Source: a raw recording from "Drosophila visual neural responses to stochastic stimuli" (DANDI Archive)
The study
The authors altered ion channel expression in single cell types of the fly motion-detection circuit to ask how the timing of excitatory and inhibitory inputs relates to speed tuning. T4 (light edges) and T5 (dark edges) are direction-selective; T4 receives excitation from Mi1 and Tm3 and inhibition from Mi4 and CT1.

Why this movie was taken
It is one of many recordings and, by its label (T4T5_GC6f_Mi4), a genetic control: Mi4 driver, no manipulation. A living female's optic lobe was imaged; T4 and T5 express GCaMP6f, brighter as calcium rises. Left: fluorescence, fixed contrast. Right: change from each pixel's 25th percentile in this clip (dF/F, -81.1% black to +611.7% white). The clip covers 0-59.69 s of a longer recording in 195 frames, each averaging 4 raw frames (about 0.31 s; assumes 13 Hz, though a header says 3 Hz). Frames appear already motion-corrected; 166 raw frames with large shifts were moved back, so black margins, jumps and edge artefacts are possible. Uniform flicker or horizontal stripes are probably stray stimulus light. The stimulus and its times are not stored; scale is unknown, and the picture may be rotated or mirrored.

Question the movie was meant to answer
How does calcium in control T4 and T5 neurons vary over time and place during a visual stimulus session?

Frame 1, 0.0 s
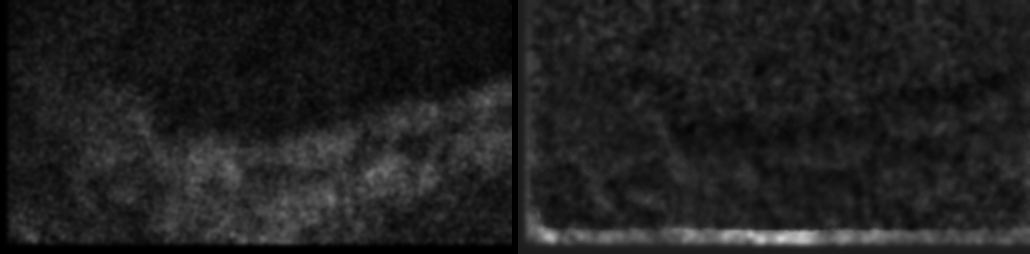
T4 and T5 neurons tell the fly which way edges are moving: T4 for light edges, T5 for dark ones. T4 dendrites lie in the medulla and T5 dendrites in the lobula; from other work, both send axons to the lobula plate, where terminals preferring each of four directions occupy separate layers. A T4 cell receives excitation from Mi1 and Tm3 and inhibition from Mi4 and CT1 at offset points in visual space. The relative timing of these inputs should let motion in the preferred direction depolarize the cell and open calcium channels, so GCaMP6f reports its response. Here Mi4 carries only the driver, so this fly should show the unmanipulated circuit against which altered channels are judged.

At the start, the neurons are near their resting calcium level. GCaMP6f dimly outlines a curved, patchy neuropil with two brighter strata flanking a darker gap, probably layered lobula plate terminals, though the layers cannot be assigned from this view. The fluorescence change across this tissue is low and nearly even, with no strongly active patch or layer; the strip along the lower border is likely a motion-correction edge artefact. Either no effective motion is being shown or responses are too weak to resolve.

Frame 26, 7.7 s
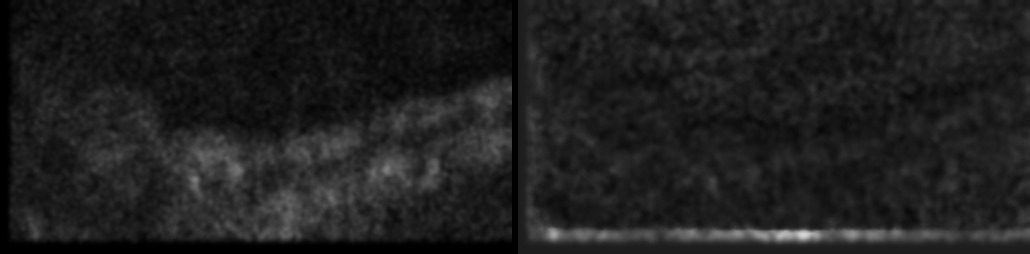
The T4 and T5 neurons stay near resting calcium for most of these 7.7 s, apart from one brief local event. From 6.8 to 7.4 s an arch-shaped clump in the upper stratum, toward the dimmer end, brightens to about three times its usual level above background, then is back near rest at 7.7 s. No other layer or patch shows a comparable rise, and the light over unlabelled tissue stays level. The two strata and their brighter clumps otherwise keep their places, so this pattern probably reflects where GCaMP6f-filled processes are densest, plus any steady resting calcium.

Such quiet is plausible in these cells: in other work, T4 and T5 respond weakly to static scenes or uniform light, because they need correctly ordered inputs across neighbouring points of the eye to depolarize strongly. The fly is probably seeing a blank or static screen, though motion outside these cells' receptive fields would look the same. The arch's event could be spontaneous, or driven by something too small to change the background light; a slight sharpening of the tissue at 7.1 s may exaggerate it.

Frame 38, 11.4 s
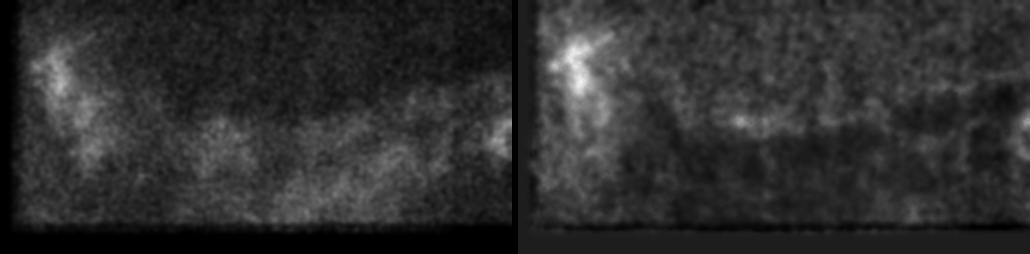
Small groups of T4/T5 neurons leave rest and take up calcium at several sites, probably because a light edge has begun to cross the screen. Light over unlabelled tissue starts to climb at about 8.3 s; the same climb begins then in three other control flies, so it is probably stray stimulus light rather than calcium. By 8.9 s GCaMP6f rises in part of the lower stratum, strongest at 9.5 to 9.8 s. That patch is still raised when, from 9.8 s, the arch-shaped clump and a group at the neuropil's brighter end also fill. Both stay active to about 11.1 s. By 11.4 s the arch has faded and a branching patch at the far, dimmer end is brightest.

Because T4/T5 arbors are arranged as a map of visual space (known from other work), separate patches mean separate parts of the view, and their overlap argues against one simple sweep. A brightening screen would favour T4, though the two types share one indicator here. Thin upright processes that brighten beyond the strata from 9.2 to 10.5 s are probably axons of responding cells.

The tissue shifts and the strata blur by 11.4 s, and the dimmer end was out of view at 11.1 s, so the last patch's onset is not seen.

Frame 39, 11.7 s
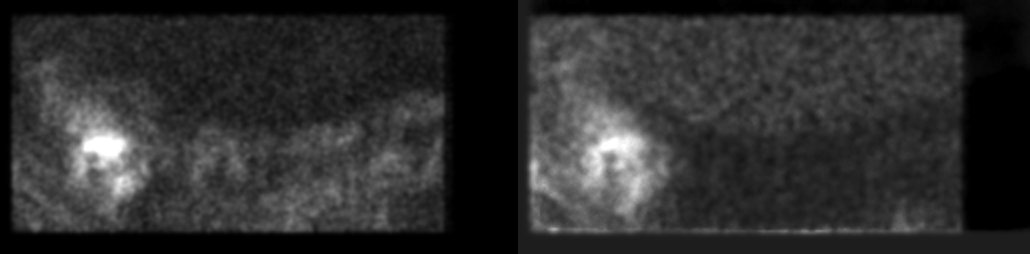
A compact group of T4/T5 processes takes up calcium strongly, next to the branching patch that was brightest 0.3 s ago. GCaMP6f now peaks in an arch with downward branches around a dark core, several-fold brighter than one frame earlier, while the outer patch has lost roughly half its peak. The rest of the neuropil shows no matching rise, which argues against stray light or a response of the whole population. An edge moving on to neighbouring points of the eye could shift excitation this way, and the light over unlabelled tissue is still climbing, as expected if a light edge is still spreading over the screen.

The outer patch's fall also fits calcium clearance: dendritic GCaMP6f signals elsewhere halve in about 0.3 s (derived from PMC5138832). The tissue has just moved enough to need a large correction, leaving a wide empty margin, so focus probably adds to the contrast between the two groups. One handover alone is weak evidence for motion direction.

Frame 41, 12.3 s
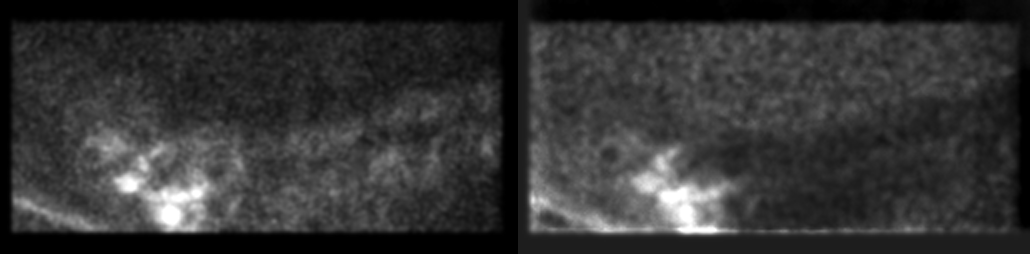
Excitation is probably moving through neighbouring T4/T5 processes, with each small group taking up calcium as the one before it recovers. The clump below the arch, only moderately bright at 11.7 s, dominates at 12.0 s with a short branch above it. By 12.3 s it has dimmed in place, and a branched group farther along, faint 0.3 s earlier, is brightest. The arch loses about half its signal between 12.0 and 12.3 s, a plausible GCaMP6f decay.

These groups hold their positions while rising and fading in turn, which focus change would not produce. An edge crossing the view could drive such a sweep through the map of visual space, while the rest of the neuropil stays quiet because the edge is not in its receptive fields. Light over unlabelled tissue is still climbing, so a light edge, and therefore T4, is the likelier source, although T4 and T5 are not separated by the indicator. Residual movement remains, and the thin strand at the corner may simply have entered focus. The direction of motion on the screen cannot be assigned.

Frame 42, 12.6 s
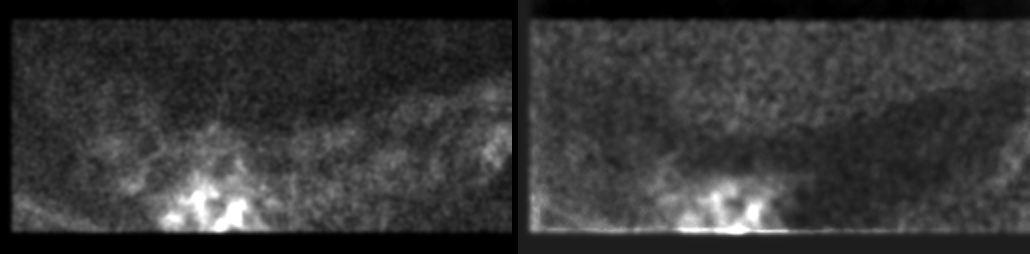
The wave of excitation has probably moved on to the next T4/T5 processes in the same direction along the neuropil. The clump that was already fading at 12.3 s is now close to its surroundings, and the brightest spot of the branched group has dimmed to a weaker remnant. Beyond it, GCaMP6f rises in several knobs and short upright branches, with a softer halo that may be finer or out-of-focus processes.

This is another handover in the same order since 11.7 s, which strengthens the case for an edge sweeping through the map of visual space. Lingering calcium in recently active cells, plus GCaMP6f decay, would leave the dimmer trail behind the leading group. The faded clump stays in place as its neighbours brighten, so tissue shift alone is a poor explanation, although the frame was realigned again here.

A faint rise at the neuropil's opposite end could be a separate response or tissue entering view.

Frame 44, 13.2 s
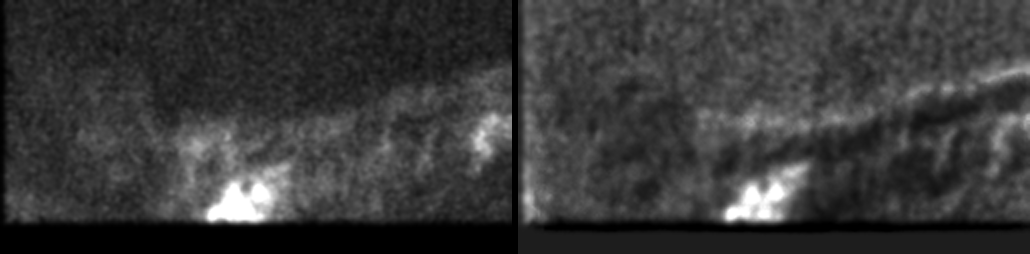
The wave of excitation has probably advanced again along the neuropil while narrowing to fewer T4/T5 processes. The knobs on its trailing side, bright at 12.6 s, fade to near their surroundings by 12.9 s. GCaMP6f then concentrates in a branched group on the leading side, which by 13.2 s is a compact, intense cluster of knobs with an oblique process extending ahead. The area of strong signal is now about half what it was at 12.0 s. The most strongly driven cells may be those whose receptive fields the edge is crossing, while calcium is cleared from those it has passed.

The labelled patch at the opposite end hardly moves sideways, so sideways tissue shift does not explain the advance. The neuropil does shift or change focus at 13.2 s, however: its upper border gains a thin bright rim beside a dark band, and fine processes sharpen throughout, so some of the cluster's crispness is probably focus. The rise at the opposite end looks like a separate calcium response: it was already under way before this shift and has grown steadily for three frames.

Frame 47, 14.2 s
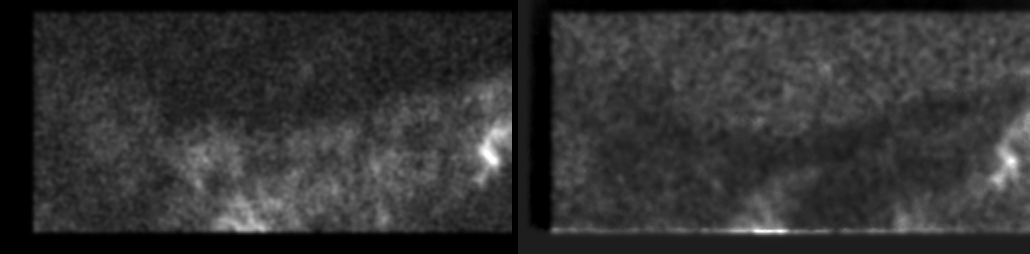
The T4/T5 processes that led the wave are recovering in place, and no new group lights up ahead of them. Their knobs and oblique process keep their arrangement while GCaMP6f falls from 13.2 to 13.8 s. The decline is uneven: one upper knob dims early, while its neighbour nearest the oblique process lasts longest. This course fits calcium clearance and GCaMP6f decay after drive ends, probably because the edge has left these receptive fields. The light over unlabelled tissue has also stopped climbing, as expected once a light edge has crossed the whole screen. The final drop at 14.2 s coincides with a large tissue shift, so focus change probably exaggerates it.

A compact, kinked process at the neuropil's opposite end is strong by 13.5 s and stays so to 14.2 s. It keeps its brightness when the shift removes the bright rim along the neuropil border, which supports calcium rather than movement. Its cells probably view another part of the screen, or respond to a different feature from the cells in the wave.

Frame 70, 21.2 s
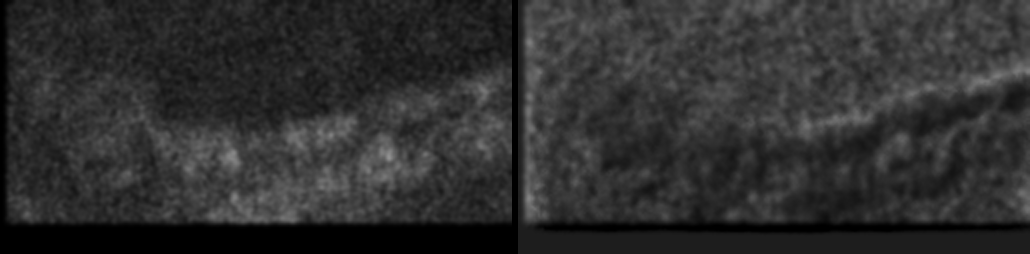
T4/T5 excitation is now scattered and intermittent rather than an orderly wave, and it probably does not follow a moving edge. The light over unlabelled tissue stays level and high until about 20.5 s, as if the screen were uniformly lit. The kinked process is much dimmer by 15.4 s but keeps its shape, and is indistinct by 16.6 s, as expected when calcium is cleared. Meanwhile a branched group at the tissue's lower edge brightens repeatedly, near 15.4, 17.2, 19.1 and 20.0 s, about 1 to 2 s apart. A small patch at the end away from the kinked process rises slowly from about 16 s, is brightest near 18.5 s, and fades over the next 1.5 s.

The same branches recur in place, and their rises do not track the tissue's sideways shifts or sharpness, so the calcium is probably real. Continuing activity under a lit screen, or motion too small to alter the background light, could drive it. The border strip inflates the lower group's dF/F, but its branches also brighten in raw fluorescence.

The lower group declines from 20.3 s, before the tissue shifts at 21.2 s and outlines the upper border, so its disappearance combines recovery with loss of focus or cropping.

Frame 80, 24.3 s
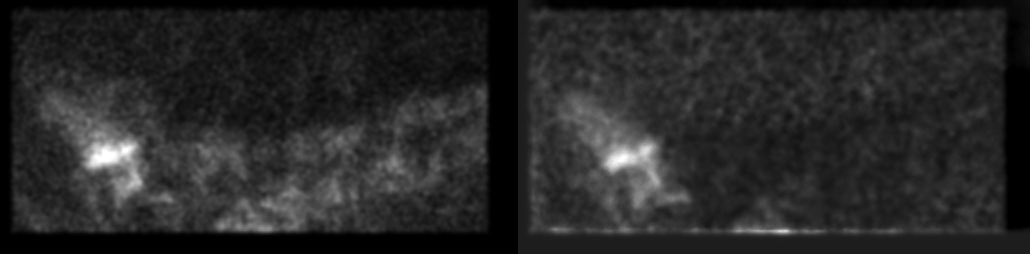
Excitation again enters the neuropil from the outer margin of its dimmer end and moves inward, probably driven by a dark edge. The light over unlabelled tissue has been falling since about 20.6 s, as it would if darkness were spreading over the screen. A pair of knobs in the lower stratum brightens at 22.8 s and is back near rest by 23.4 s, a brief local response. At 23.7 s GCaMP6f glows at the outer margin; at 24.0 s an oblique band reaches inward from it; by 24.3 s a bright bar with downward branches lies farther in, with a dimmer, diffuse trail leading back. An edge crossing the view could recruit neighbouring cells in this order, leaving decaying calcium behind, while the strata stay quiet because their receptive fields are not being crossed.

The frame was realigned at 24.3 s and the strata are blurrier, so focus may exaggerate the last jump, but three ordered steps support a sweep. A dark edge would favour T5, which this indicator cannot separate from T4.

The lower-edge group partly returns at 21.8 s, so its loss at 21.2 s was partly movement or cropping.

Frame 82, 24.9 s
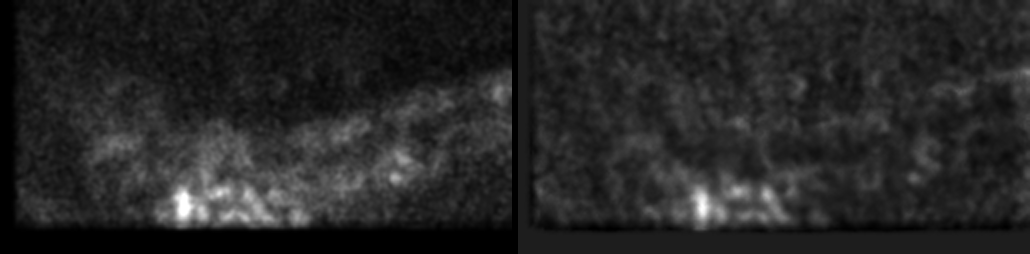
T4/T5 excitation has probably passed from the bar-and-branch group to processes farther in along the neuropil, at the tissue's lower edge. The bar fades in place over about 0.6 s, a reasonable course for calcium clearance and GCaMP6f decay. The lower-edge group shows a soft rise at 24.6 s, then by 24.9 s contains an intense upright process near the bar's lowest branch, with knobs and short branches beyond it.

This step, after the outer glow, the oblique band and the bar, strengthens the case for a sweep. It follows the path of the 11.4 to 13.2 s wave, inward along the lower edge, but the background light is now falling instead of rising. The same direction of motion has therefore probably returned with opposite contrast, first a light edge and now a dark one. From other work, T4 and T5 cells with the same preferred direction end in the same lobula plate layer (PMC5582866), which would place both responses along one path.

The tissue refocuses or shifts at 24.9 s, sharpening fine processes and the upper border. That probably exaggerates the upright process's crispness and explains the weak knobs in the lower stratum, but not the bar's decline, already under way at 24.6 s.

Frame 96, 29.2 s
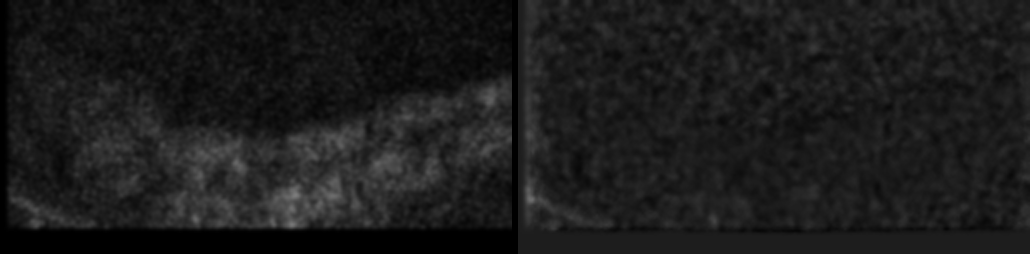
The T4/T5 neurons finish this response and return to rest, after excitation moves one more step along the lower edge. By 25.5 s the intense upright process is much dimmer, while GCaMP6f peaks in a knob farther along and in a spot beyond it; a few upper-stratum patches rise with them. This handover continues the order seen since 23.7 s, supporting an edge crossing successive receptive fields. The knob is weak by 26.5 s and the farther spot fades more slowly, as expected if it was driven later and calcium is still being cleared. The light over unlabelled tissue levels off low by about 26 s, as if a dark edge had finished crossing.

The clump at the dimmer end, where the bar had been, is raised again from 25.8 s and stays modestly so until about 28.3 s. This outlasts the movement that outlines the upper border near 27 s, so it is probably a weak second response of cells in that area, though a slow change of focus could contribute.

No strong new group follows, and by 29.2 s dF/F is flat across the neuropil. The thin corner strand reappears amid this quiet, probably because tissue shifted.

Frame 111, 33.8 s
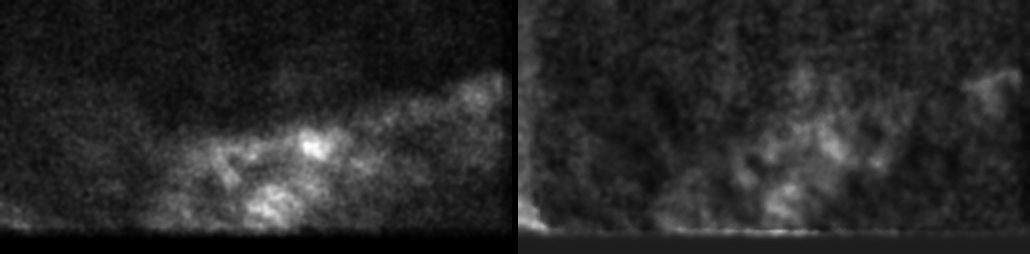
The T4/T5 neurons stay at rest until about 32.3 s, then excitation starts at the neuropil's far, brighter end and spreads toward the dimmer end. GCaMP6f rises along the upper border of the brighter end at 32.6 s and is strongest there at 33.2 s. From 32.9 s a compact knob and its neighbours in the upper stratum fill. By 33.8 s the far end has fallen to less than half its peak, the knob is still bright, and a lower-stratum clump and branches toward the dimmer end have joined.

The active region's centre moves steadily toward the dimmer end through these frames, so an edge entering successive receptive fields is the best explanation, with a broad band of cells active at once. The light over unlabelled tissue begins to climb at about 33.3 s, which suggests a light edge. If the strata are lobula plate layers, cells preferring different directions may be responding together, but this view cannot show that.

The rim at 33.2 s may partly be movement, as similar rims were before, and the blur at 33.8 s probably exaggerates the spread. The corner strand's persistence through the quiet seconds fits a structure held in focus better than a brief response.

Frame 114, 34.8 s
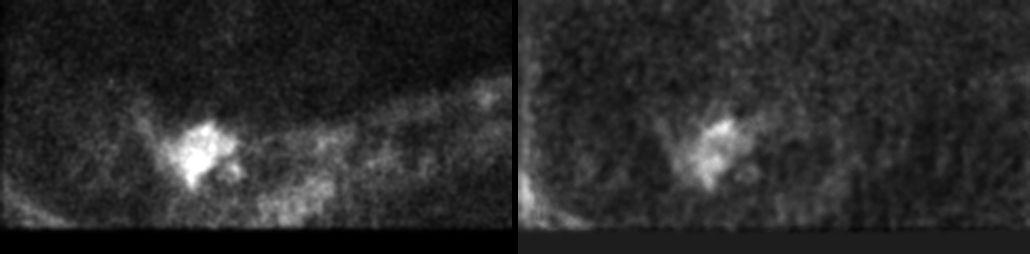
T4/T5 excitation passes from the upper-stratum knob to a compact group of branched processes nearer the neuropil's dimmer end, continuing the spread that began at the brighter end. These branches, already raised at 33.8 s, fill with calcium within about 0.3 s, and GCaMP6f outlines an intense arch with knobs at 34.2 s. By 34.5 s the outer side of the arch dominates and a lone inner knob is still bright. By 34.8 s that knob has largely faded while the outer cluster persists, and the upper-stratum knob is near its surroundings.

An edge crossing successive receptive fields explains this order. It runs roughly opposite to the 23.7 to 25.5 s sequence, so motion has probably reversed. The light over unlabelled tissue is still climbing, as expected for a light edge, which would favour T4.

The tissue shifts by 34.8 s and the corner strand lengthens, so the cluster's changed outline is probably partly focus. The oblique process just beyond the cluster is faintly raised, and may be the next to be driven or may have come into focus.

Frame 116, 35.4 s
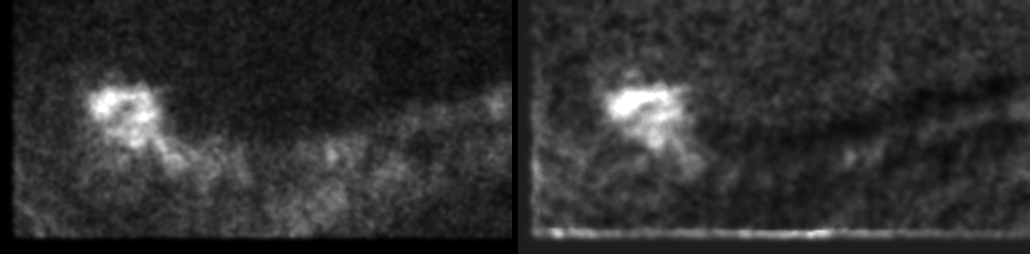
T4/T5 excitation has moved two more steps toward the outer margin of the neuropil's dimmer end. The cluster that dominated at 34.8 s falls to about half by 35.1 s and is little above rest at 35.4 s, while the oblique process on its outer side becomes intense. By 35.4 s calcium is highest in a looped group of branches farther out, with a weaker stalk and knob trailing back toward the earlier cluster.

The bright spot at the neuropil's opposite end hardly moves, so sideways shift cannot explain the advance. An edge crossing successive receptive fields fits better, and this longer run strengthens the case for motion opposite to the 23.7 to 25.5 s sequence. The run also takes a different path: it follows the upper side of the neuropil, where the inward runs followed its lower edge. From other work, T4/T5 cells preferring opposite directions end in different lobula plate layers (PMC5582866), so two layers may be answering two directions, though layers cannot be identified here.

The cluster's halving in about 0.3 s is within reach of GCaMP6f. The lower-stratum clump softens and a dark band borders the upper edge by 35.4 s, so movement may still sharpen these handovers.

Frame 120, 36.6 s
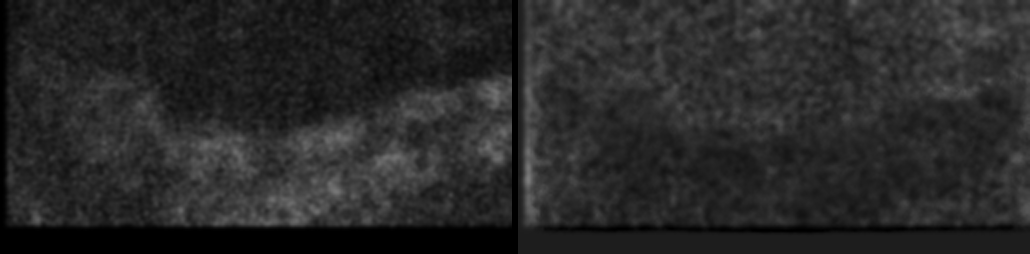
The T4/T5 processes at the outer margin of the neuropil's dimmer end recover, ending the run of excitation that began near 32.6 s. GCaMP6f in the looped group falls by about half in each 0.3 s step, turning diffuse at 35.7 s, weak at 36.0 s and near its surroundings by 36.3 s. That even course fits calcium clearance and indicator decay, with blur at 35.7 s softening the outline.

As the loop fades, GCaMP6f rises beyond it toward the neuropil's outer edge, peaking weakly at 35.7 s and remaining as a faint spot at 36.0 s. Because this outer part peaks one frame after the loop, it is probably the last step of the outward sweep, though tissue blur makes it less certain than the earlier ones.

No strong new group follows. The light over unlabelled tissue is still climbing, so the edge is probably still on the screen but has passed beyond the receptive fields of the cells imaged here. By 36.6 s the strata look clearer, but their dF/F stays flat, which fits resting neurons after a tissue shift.

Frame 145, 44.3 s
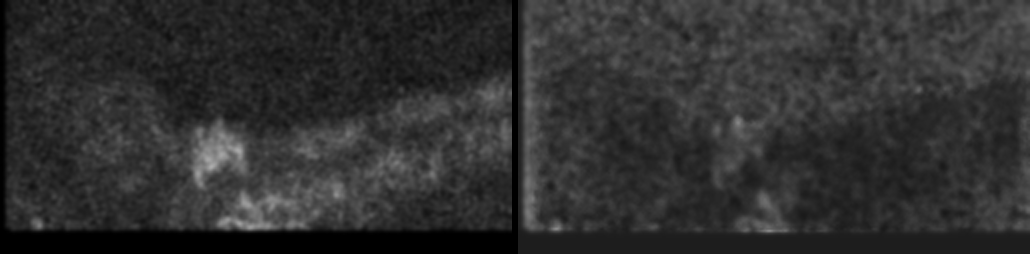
T4/T5 neurons respond in two separate episodes, with a return toward rest between them. A compact set of upright branches in the upper stratum starts to fill at about 37.5 s, is brightest at 38.5 s, and is still high at 39.1 s with the outline of a loop and one bright knob. A fainter process runs toward the lower edge. The group loses about half its signal by 39.4 s and is near its surroundings by 40.6 s, so the fall is mostly calcium clearance, with the blur adding to it. The light over unlabelled tissue levels off near 38 s, so this may be the last response to the edge as it finishes crossing.

From 41.2 s the arched group toward the dimmer end brightens in three brief pulses, at about 41.2, 42.8 and 44.3 s, dimming between them. Lower-edge branches are active over the same seconds. The background light stays level, and there is no handover to neighbours, so a moving edge is not the obvious cause. Recurrent activity under a lit screen, like that between 15 and 20 s, is a better match; the brighter end stays quiet, which argues against population-wide excitation. The border strip inflates the lower-edge dF/F, although these branches brighten in raw fluorescence too.

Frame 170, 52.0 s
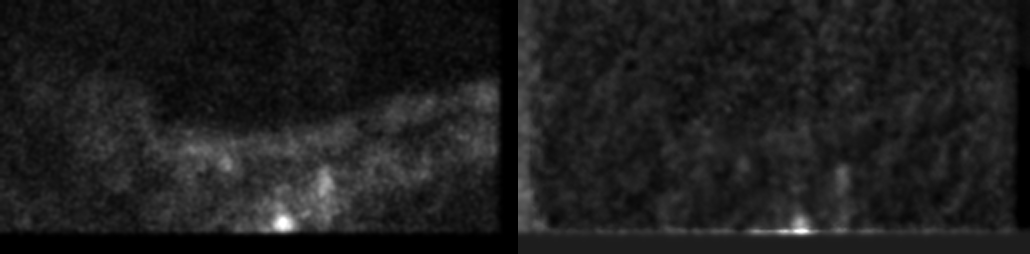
T4/T5 excitation sweeps outward through the upper side of the neuropil toward the dimmer end, probably following a dark edge, and lower-edge cells respond separately afterwards. The arch is near its surroundings by 45.2 s, and a thin kinked process at the lower edge, nearer the brighter end, is active at 45.5 to 45.8 s. From 46.2 s GCaMP6f fills patches of the upper stratum, then is brightest in the arch and its knobs at 47.1 s, in the oblique process on its outer side at 47.4 s, and in patches farther out at 47.7 s, fading by 48.0 s. Each group gives way to the next without a pause, as receptive fields crossed in turn would.

This is the path and direction of the 32.6 to 35.7 s run, yet the light over unlabelled tissue now falls from about 46 s and is low by 50.5 s. The same direction of motion has probably returned with opposite contrast, which would favour T5 now and T4 then.

The sweep has ended by 49.5 s. A lower-edge knob then rises from about 49.8 s, peaking at 52.0 s beside an upright process. The border strip inflates the knob's dF/F, but raw fluorescence rises too. The background light is steady and low during most of this rise, so its cause is unclear.

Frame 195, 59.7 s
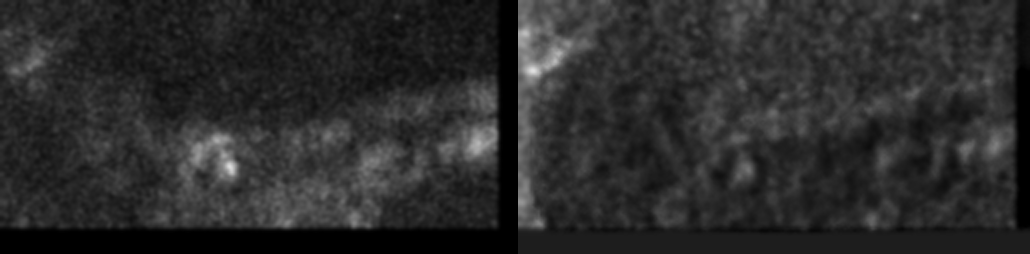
T4/T5 neurons recover from the lower-edge response, rest for a few seconds, then respond at separate sites as the clip ends, probably to a returning light edge. GCaMP6f in the lower-edge knob is weaker by 53.2 s and near its surroundings by 54.5 s, while the nearby upright process is faintly bright again at 56.0 s.

By 57.2 s a lower-stratum clump toward the brighter end has begun to rise, and from 57.5 s light over unlabelled tissue climbs. From 58.2 s a group of knobs in the upper stratum, toward the dimmer end, fills with calcium, peaking at 58.8 s while the first clump fades. By 59.7 s that group keeps only a dimmer arch and knob, and clumps nearer the brighter end are active.

This closely repeats the response near 9 to 11 s, about 48 s earlier: much the same places, the same order, and the same climb in background light. The stimulus has therefore probably begun a second cycle, and these cells answer it again in similar fashion. The patch at the outer corner at 59.7 s lies near where the dimmer end lit up at 11.4 s, so it may be a further response, although tissue entering view remains possible.

